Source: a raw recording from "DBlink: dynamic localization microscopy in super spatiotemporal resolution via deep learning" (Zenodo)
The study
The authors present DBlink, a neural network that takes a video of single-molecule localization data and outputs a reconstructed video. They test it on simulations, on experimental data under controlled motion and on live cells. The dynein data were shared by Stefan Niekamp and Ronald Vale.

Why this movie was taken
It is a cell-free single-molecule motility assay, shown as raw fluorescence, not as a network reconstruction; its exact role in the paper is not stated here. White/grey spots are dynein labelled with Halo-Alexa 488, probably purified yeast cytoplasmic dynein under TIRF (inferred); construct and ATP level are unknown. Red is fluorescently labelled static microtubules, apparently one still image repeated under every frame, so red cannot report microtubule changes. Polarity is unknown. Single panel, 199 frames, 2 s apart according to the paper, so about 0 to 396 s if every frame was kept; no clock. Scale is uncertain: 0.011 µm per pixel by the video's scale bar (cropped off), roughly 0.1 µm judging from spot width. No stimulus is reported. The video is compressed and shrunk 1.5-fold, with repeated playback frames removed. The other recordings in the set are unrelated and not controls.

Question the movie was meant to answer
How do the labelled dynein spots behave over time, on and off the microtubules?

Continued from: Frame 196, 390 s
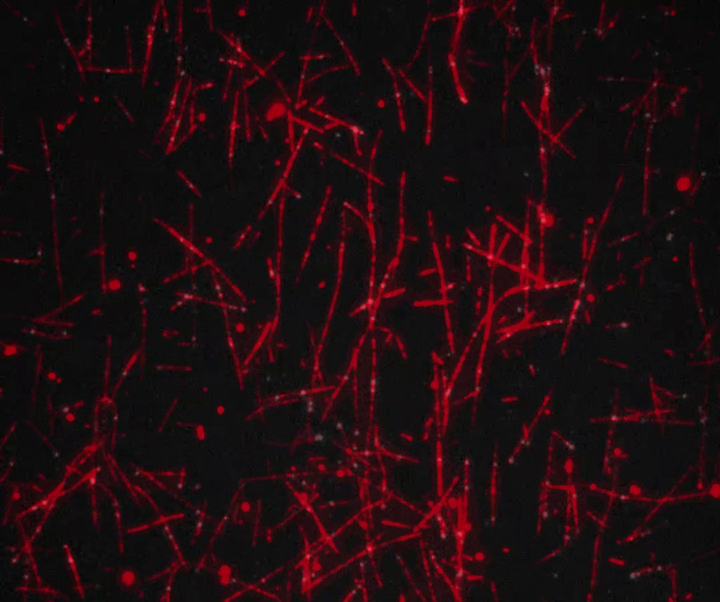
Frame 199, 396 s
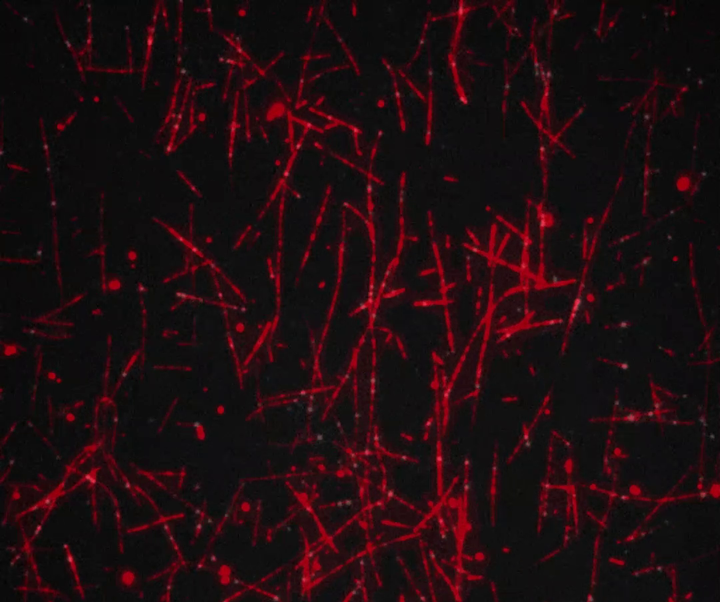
Dynein is still binding, walking and letting go on a scale of seconds as the recording ends. On the isolated slanted filament right of centre, the motor at the lower end at 390 s is gone by 392 s, a visit of one or two frames. The site near mid-length stays occupied through 396 s: one motor holds at the junction while a second, arriving beside it by 390 s, climbs a short way past it. Brief landing, slow attachment and walking thus occur within one filament in six seconds.

Farther right, a motor sits at the end of a short dim filament throughout, already in place at 390 s, so end residence can outlast a single visit. The loose column left of the central filament loses its brighter spots, and one of those remaining shifts upward along it, as motors there did before.

The tracks remain loaded at the end, so resupply probably balanced release and bleaching in the later minutes. Purified dynein here does walk: each well-separated filament carries its motors one way, at speeds from a slow creep to several spot widths in ten to twenty seconds, although which end is minus is inferred from the motor, not marked.

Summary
Dynein binds microtubules through its stalk tips and, given ATP, steps along them. In this cell-free assay the tracks are fixed, and the motors bind, walk, pause, and release or bleach. At 0 s dynein already dotted many filaments and was sparser between them. From the first seconds motors moved along their tracks, climbing the long central filament and its neighbours (0–26 s) and running to filament ends (by about 42 and 62 s). Each well-separated filament carried its motors one way: up on the central filament, down on the faint track just left of it (62–90 s, again from 236 s). Typical runs covered one spot width in about 5 s, roughly 0.05–0.1 µm/s if spots are diffraction-limited, close to the roughly 0.1 µm/s known for yeast dynein [PMC3438448]. Others crept: one on an isolated filament stayed bound from 0 to about 312 s and moved only about seven spot widths. The slanted filament descending from the crossing filled by 340 s as motors climbed it, then thinned by 356–364 s. Tracks remained loaded at 396 s, with a modest early fall and then a level count, so fresh binding probably offset release and bleaching. Compression makes counts approximate, and the repeated tubulin image cannot report microtubule changes.

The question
Largely answered for motors on microtubules. They walk, and direction is set by the track: 47 of 48 tracked runs on the central filament went the same way, and all runs on several isolated ones did, as expected for one motor type reading lattice polarity. Of tracked spots lasting 20 s or more, about 70% moved more than one spot width and fewer than a fifth hardly moved, so a nearly still fraction coexists with walkers. Stays range from one or two frames (390 s) to about five minutes (0–312 s). Off the labelled tracks, tracked spots were few and mostly brief; several apparent off-track spots, including a bright one at 66–74 s and a vertical column, lie on short or dimly labelled microtubules. Absolute speed and run length depend on the uncertain scale, the end reached is only inferred to be minus, and mid-track loss by release or bleaching remains inseparable.

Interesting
1. One motor crept along an isolated filament for about five minutes, some ten times slower than typical walkers. It could be a damaged or partly inactive dimer, or several motors together. In other work, yeast dynein slowed by saturating Lis1 moves at about 7 nm/s and stays attached for minutes [PMC3438448], but no Lis1 is reported here. Confidence is high for slow directed motion, low for cause. Photobleaching-step counts and ATP titration would test this.

2. Adjacent filaments carry motors in opposite directions (central and faint tracks, 62–90 and 236–272 s). The motors probably reveal the polarity of microtubules that happened to land antiparallel. Confidence is high for opposite travel, moderate for polarity. Polarity-marked microtubules would test it.

3. Crowds can form when a faster motor catches a slow one and dissolve as it draws ahead (central filament, 0–40 s), or as motors leave a junction (300–340 s). Whether slow motors or crossings delay others is unclear. Confidence is moderate for the catching up, low for any hindrance. Faster imaging at sparse labelling, comparing speed before, beside and after a slow motor or crossing, would separate delay from overlap.

